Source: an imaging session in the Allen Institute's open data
# VIP cells shift from well-known images to the gaps between them within minutes

The mouse in this recording had seen the same eight photographs in 44 earlier sessions. Its visual cortex had every reason to treat them as familiar, and in VIP interneurons familiarity has a known signature. These cells are excited by new images, whereas familiar ones suppress them and leave them to fire in the grey gaps in between.

For the first few minutes of this session, the well-known pictures excited the VIP cells, as new pictures do in other studies. Then, over about seven minutes, the population moved its activity from the images to the gaps. The familiar pattern emerged on the day, at a time when the mouse was already answering most changes. Once in place, that pattern depended strongly on where a cell lay and on how long it had been since the mouse last stopped to lick.

## The circuit and the task

VIP cells are inhibitory neurons named for the vasoactive intestinal peptide they make. Other work has shown that they inhibit somatostatin interneurons, which in turn inhibit both pyramidal cells and the VIP cells themselves (Millman and colleagues, eLife 2020). Active VIP cells can therefore release the cortex from inhibition, and the two interneuron types can tip like a seesaw. Running recruits VIP cells. Their different responses to new and familiar images were described by Garrett and colleagues (eLife 2020), who compared separate sessions.

Here, calcium signals were recorded about 11 times a second from 74 VIP cells in one adult female mouse. Thirty lay in primary visual cortex (V1), and the rest in three higher visual areas: 18 in the lateral area (LM), 12 in the anterolateral area (AL) and 14 in the anteromedial area (AM). Most were 175 µm below the surface. Ten, in V1 and LM, were at 275 µm and are called deep here. Activity is given as a percentage of each cell's resting brightness, either as a change or as a level above the cell's quiet floor.

For an hour, an image flashed for 0.25 s every 0.75 s, and the mouse earned water by licking within 0.75 s when the image changed. Five changes in the first minute came with free water. On 201 occasions a flash was left out, something this animal had never met before. The mouse ran, slowed, stopped to lick and ran again. It licked within a second of 205 of the other 227 changes, 137 times soon enough for water, and also made unrewarded guesses, typically about 5 s after its previous lick. A grey screen and a short repeated film followed the task.

## From the images to the gaps

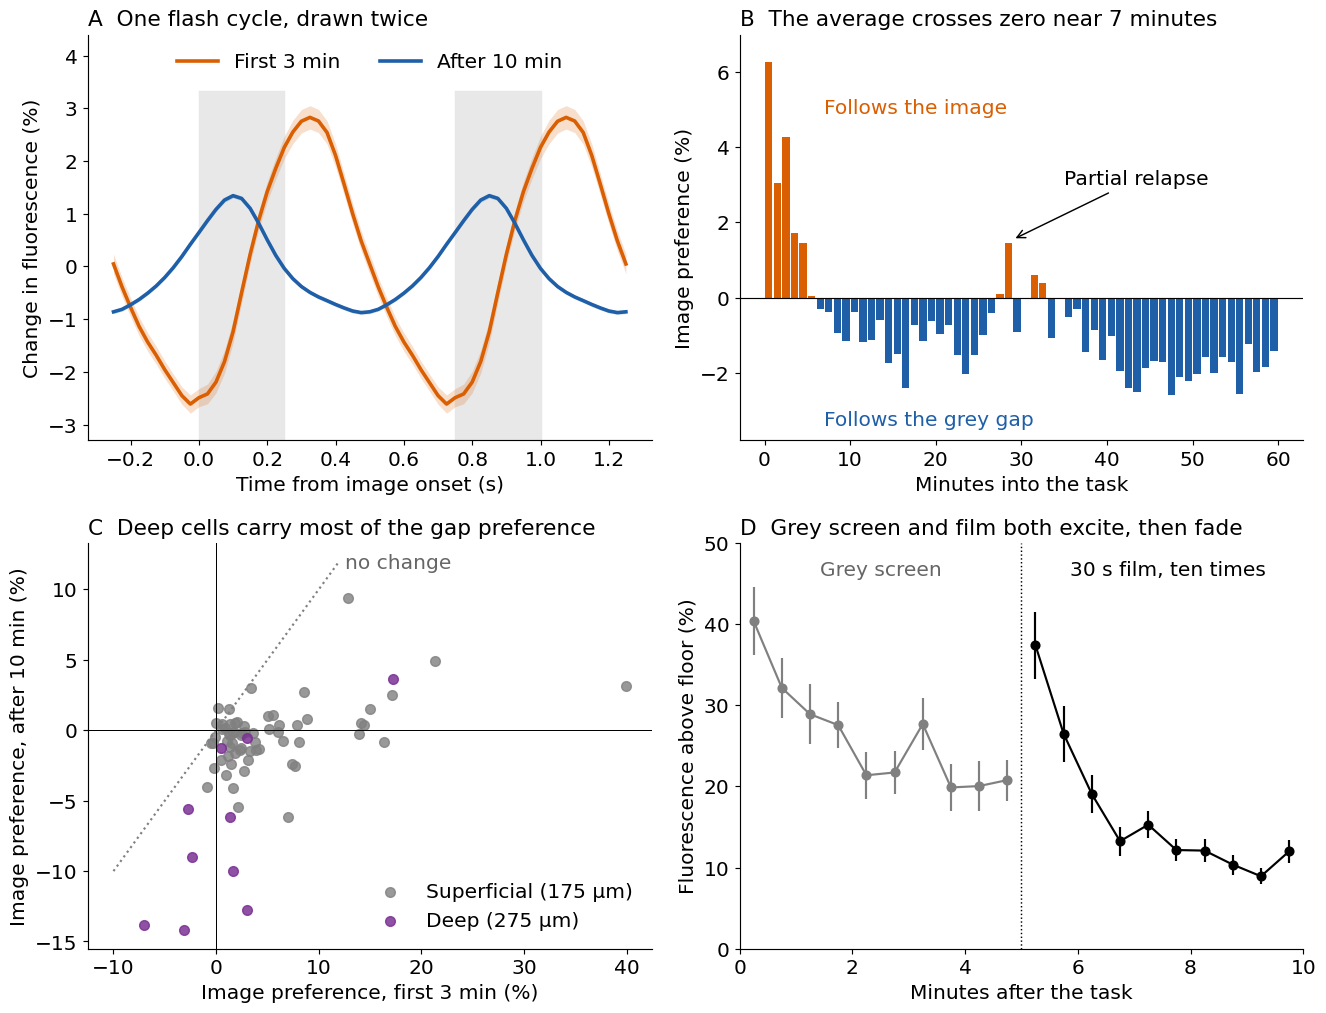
**The population reverses its rhythm.** In the first three minutes, VIP activity was lowest as each image appeared (shaded in panel A), then rose to a peak at 0.33 s. After ten minutes it climbed during the grey gap, peaked about 0.1 s into the image and fell. A cell's image preference, meaning its signal just after the image minus its signal at the end of the gap, captures the difference. The population average went from +4.5% to −1.3%. It decayed with a time constant of about 4 minutes and crossed zero at about 7 minutes (95% interval 6 to 8; panel B).

Of the 74 cells, 69 shifted towards the gap (panel C). At first, 38 reliably preferred the image and only one preferred the gap. Later, 37 preferred the gap, and 20 kept a mostly weak preference for the image. Only 13 cells made a reliable reversal, because the two extremes were held by different cells. The ten most image-driven cells, nine of them superficial, dropped from +19% to +3%. The ten that ended up most devoted to the gap, seven of them deep, went from about zero to −9%. The shift thus quietened one group and brought out another. The superficial cells as a whole ended close to neutral (−0.4%), and the ten deep cells (−7%) supplied three quarters of the population's gap preference.

The mouse ran more slowly early on, and its VIP cells were generally more active, as they had been just before the task began. Yet later flashes with the same running speed, pupil size and overall VIP activity still showed the gap pattern (−2.1%). Image preference fell for all eight pictures, though for one it stayed above zero, and the fall was about five times larger in the cell bodies than in the surrounding tissue. Timing did not slip either: the small jolt of the brain at each stop kept the same delay from the wheel, within about 0.05 s, all hour. Nor was the mouse relearning the task, since it answered 11 of the 13 changes in the first five minutes, six of them in time.

A probable mechanism is that somatostatin cells gain the upper hand during each image. They are known to become more active as a stimulus grows familiar over days (Hayden and colleagues, Journal of Neuroscience 2021). They were not recorded here, and a weakening of the excitation reaching VIP cells could also contribute.

**The switch may follow exposure, and it can slip back.** During the first ten minutes, allowing for each picture's own strength, the decline followed the number of times that picture had been shown that day somewhat better than it followed the clock. The two are closely tied, so this is only a hint that each picture is habituated separately.

VIP activity also faded over minutes with no pictures at all (panel D). When the task gave way to a grey screen, it jumped to 40% and then sank to 22%. The film raised it again to 37% during the first showing, and it fell to an average of 11% over the last five, although the mouse ran faster. Each time, 70 of the 74 cells declined. These cells may therefore respond to any change of circumstances and then settle, and the opening of the task could be another instance.

The switch was also reversible. Near minute 28, VIP cells surged for about ten seconds, most strongly in AM, where they reached four times their usual level. For the next eight minutes the population lost its gap preference (+0.1%, against −1.5% in the rest of the settled period), and the mouse ran faster. Then the preference returned. The cause is unknown, and what the eye received may have changed: the pupil shrank by a sixth in area at the surge, and the eyelids narrowed a few minutes later. My guess is that exposure tips the seesaw towards somatostatin cells, and that a change of brain state or of visual input can push it part of the way back.

## When an image goes missing or changes

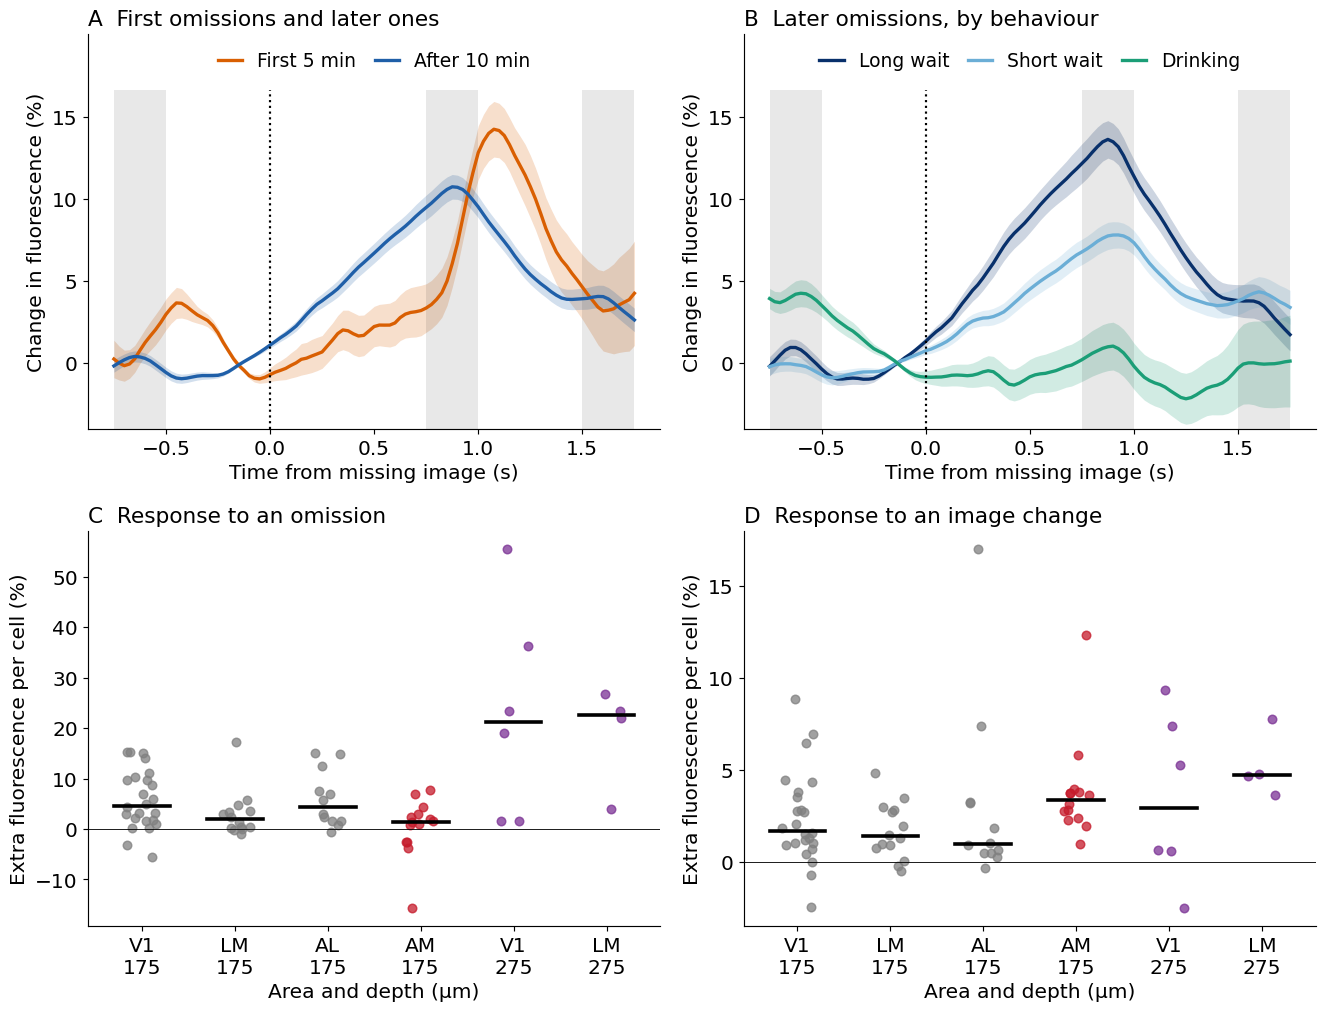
**The first omissions drew little response until the image came back.** VIP cells are known to ramp up when a familiar image is omitted. If that ramp signalled surprise, the first omissions an animal ever met should produce the largest ones. The opposite happened (panel A). On the very first omission, the population rose by only about 1% during the blank and then jumped by 17% when the next image arrived.

The 12 omissions that found the mouse running in the first five minutes gave a rise of 2.7%, indistinguishable from the 1.6% over an ordinary flash cycle. The returning image then added 9.2%, about twice as much as an ordinary image at that time, whether or not the mouse licked at it. After ten minutes, the blank produced a rise of 8.0%, against 1.2% for an ordinary cycle, and the returning image ended the rise. The deep cells were a partial exception: they already ramped in the first minutes, at about half their later size.

The settled ramp began before the missing image was due and ran through that moment without a kink. It looks like the ordinary rise between flashes, left uninterrupted. Nitzan and Buzsáki (Science Advances 2025) drew the same conclusion from spikes in visual cortex. The probable mechanism is release from the inhibition that each image brings, so that a large ramp appears only once images have become suppressive. The mouse did not treat the blank as a target either. After a wait of at least 3 s, it licked at 2% of omissions but at 56% of the images that followed them, compared with 17% of ordinary repeats.

**Deep cells carry the gap most strongly, and AM favours change.** Once settled, 47 of the 74 cells were reliably more active during an omission and six were less active. The median response was 23% in the deep cells and 3% in the superficial cells of the same two areas (panel C). Responsive deep cells also rose sooner, reaching half their height 0.20 s after the image was due, against 0.34 s. Deep cells gave about three times larger signals in general, so relative to each cell's own range their advantage was about twofold. Beyond this depth difference, the cells showed no repeatable order of recruitment.

AM stood apart. Only 4 of its 14 cells increased their activity during omissions, compared with 35 of the 50 other superficial cells, and another four AM cells decreased. It was also the only area whose average never came to prefer the gap. Image changes, however, excited 9 of its 14 cells, against 19 of 60 elsewhere (panel D).

This change response is measured against repeats at which the mouse also licked, so licking alone does not explain it. It averaged 2.8% and reached half its height at 0.13 to 0.14 s in all four areas, with no sequence from V1 outwards that imaging this slow could detect. That was ahead of the mouse, which had halved its speed by about 0.3 s and usually licked later than 0.5 s. A large change response did not go with a large omission response (rank correlation −0.10, or about −0.4 relative to each cell's range), but did follow a cell's image preference in the opening minutes (+0.38). A change may briefly uncover the same visual excitation that dominated at the start, by using inputs that have not just been adapted. There is little sign of one general surprise signal shared by both events.

These signals are spread thinly. On held-out trials, a typical single cell told an omission from an ordinary flash in 58% of paired comparisons, where chance is 50%. Ten random cells reached 80% and all 74 reached 94%, while the six deep V1 cells alone managed 86%. Telling a real change from a mistaken guess was harder: 68% with ten cells and 80% with all.

**Each picture sets its own sustained pattern of activity.** In 67 of the 74 cells, the level of activity depended on which image was being repeated. A typical cell was about twice as active with its best picture as with its worst. While the mouse ran, the levels across the population identified which of the eight images was showing on 77% of held-out repeats, against 12.5% by chance and 15% from running, the eye and brain movement. The pattern lasted through the grey gaps (72%), whereas the small step at each flash identified only about 30%. The calcium signal's slow decay contributes to this persistence. Probably each picture gives each VIP cell a different balance of excitation and inhibition from its tuned neighbours.

## Waiting and acting

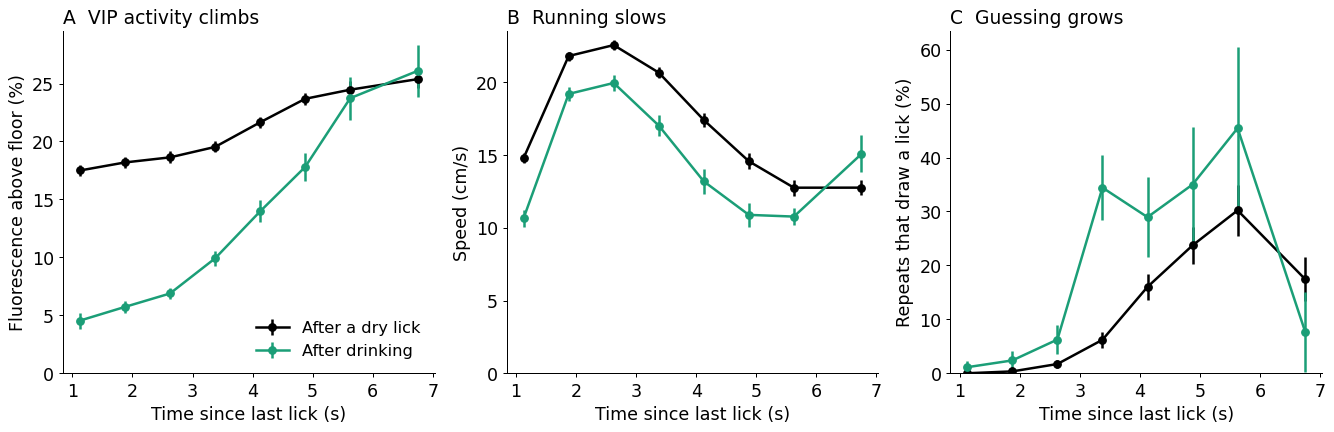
**VIP activity builds between stops, probably as a slow response to running.** Beneath the flash rhythm lay a slower one, reset each time the mouse stopped to lick. After an unrewarded lick, activity climbed from 18% at 1.5 to 3 s to 24% at 4.5 to 7.5 s. Over the same interval the mouse slowed from 22 to 14 cm/s, so its speed at the moment cannot explain the climb. Its running over the preceding several seconds largely can. Allowing for that history cut the climb from 1.2 percentage points per second to 0.3 or less, and left only a handful of cells that grew reliably with the wait.

The response to omissions also grew with the wait (panel B of the previous figure). The excess over an ordinary flash was 5.0% within 2.5 s of a lick and 8.6% after longer waits. While the mouse drank, the superficial cells gave essentially no omission response (0.2%). The same blank screen could therefore yield a large ramp or none.

The task only delivers a change after the mouse has held off licking, typically for 4 to 6 s, so the build-up could also reflect the growing chance of a reward. One comparison argues against this. About 3.5 s after drinking, a change was four times as likely as at the same time after a dry lick (21% against 5%), yet VIP cells were only about half as active. My guess is that a slow input tied to running, perhaps from acetylcholine-releasing neurons, takes seconds to recover from each stop. Waiting and running were too closely linked to exclude a smaller part for expectation.

**The build-up does not look like a command to lick.** Population activity peaked 0.3 to 0.6 s before the first lick and was already falling when the tongue reached the spout. But among repeats that came after a wait of 3 s or more, the average level before the image barely distinguished those that drew a guess from those that did not (54% of paired comparisons). The pattern across cells did better, at 74%. The mouse's own speed, pupil and recent history scored 80%, and adding the cells improved nothing.

Two further observations point the same way. About 3.5 s after drinking, when its VIP cells were still quiet, the mouse guessed at 34% of repeats, against 6% at the same time after a dry lick. And higher activity before a change went, if anything, with slightly slower licks (rank correlation 0.17). The cells probably receive information about the animal's state and use it to adjust the local circuit, while the decision is made elsewhere.

## Water

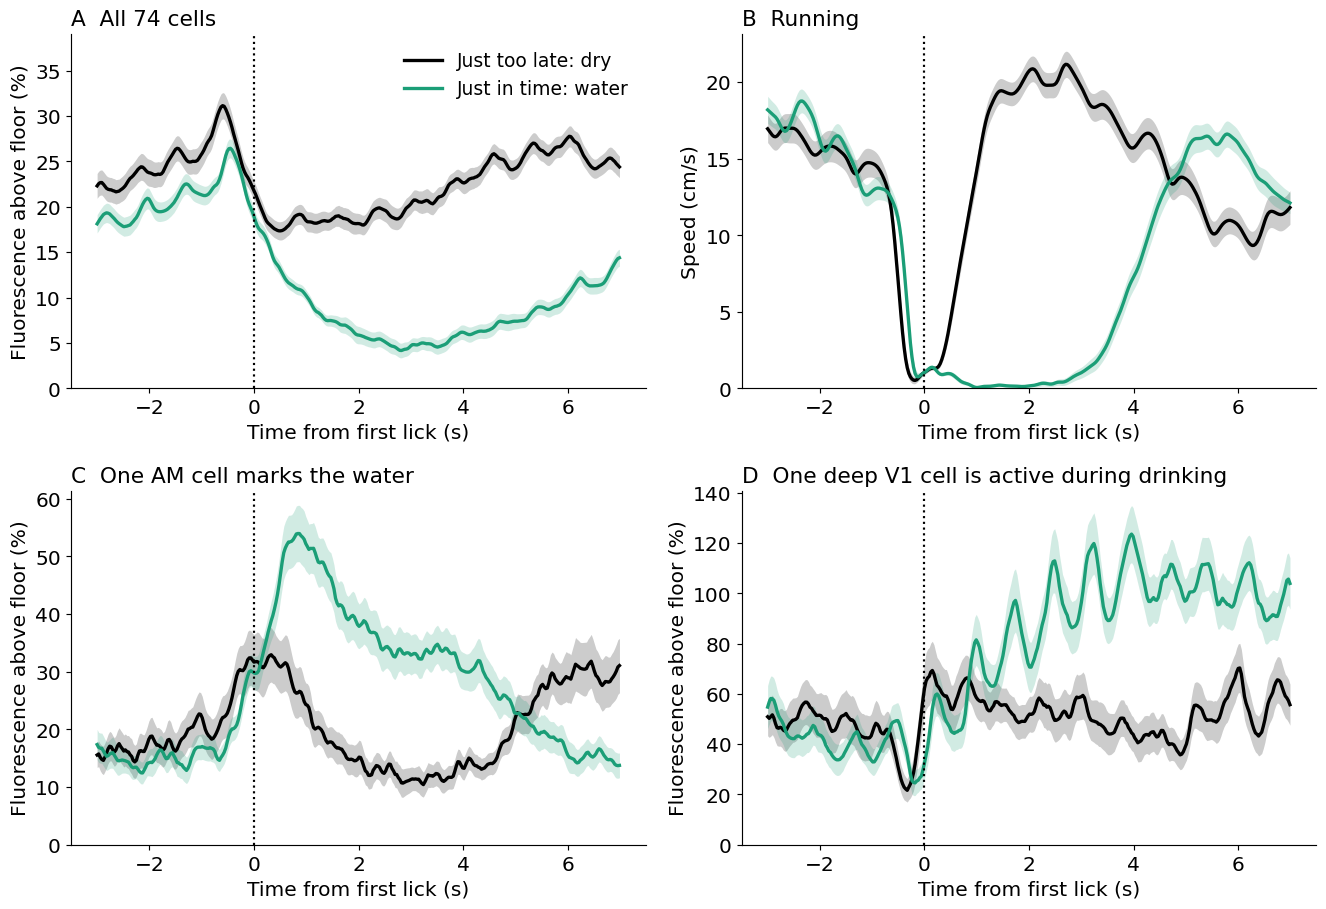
**Reward is followed by quiet in nearly every cell.** This mouse was slow, and 67 of its 90 scored misses were licks that came just after the deadline, within a second of the change. They make a natural comparison with its 85 slowest rewarded licks. In both cases the mouse saw a change, stopped and licked, but only in one did water arrive.

Water brought no population burst. Activity fell from 21% before the lick to 5% two to three seconds after it, and 68 of the 74 cells declined reliably. After a dry lick it fell only from 25% to 19%. This contrasts with mice learning an auditory task, in which reward activated most VIP cells across the cortex (Szadai and colleagues, eLife 2022). Long training may have made the reward too predictable to evoke that response, although the missing water did not evoke a burst either.

Much of the fall probably reflects standing still, because a pause in running before the task lowered activity just as far. The quiet outlasted the pause for drinking. With the mouse back at about 20 cm/s, activity was 6% after drinking and 18% after a dry lick. Cells that follow running with a lag of seconds would behave this way after the longer stop, so the water itself need not be the cause.

Only two cells were more active after water than after a dry lick. One, in AM, separated the outcomes within half a second, while the mouse was nearly still in both cases, and peaked at about 0.8 s. The other, deep in V1, more than doubled its activity during drinking while continuing to pulse with the flashes. Its omission response grew from 39% during long waits to 112% during drinking, the reverse of its neighbours. Both cells' responses to water weakened in the second half of the session. They may belong to distinct VIP subtypes, or simply be released when the other VIP cells fall quiet.

## What this adds up to

In this one mouse, the familiar pattern of VIP activity was a state that the circuit entered within minutes and could partly leave again. An average over the whole hour would show the expected gap response and hide the opening altogether. Because this was also the animal's first day with omissions, it remains open whether the switch happens every day, although image responses were already strong in the opening minute and faded from there. No new pictures were shown, so the likeness to a novelty response rests on other studies. The depth and area differences rest on ten deep cells and one patch of AM.

If VIP cells do lift inhibition from their pyramidal neighbours, as other work indicates, then the timing of that lift changed during the session. At first it followed every picture. Later it came just before each picture, most strongly from the deep cells. It differed from one picture to another, grew over each bout of running, and was withdrawn while the mouse stood and drank.

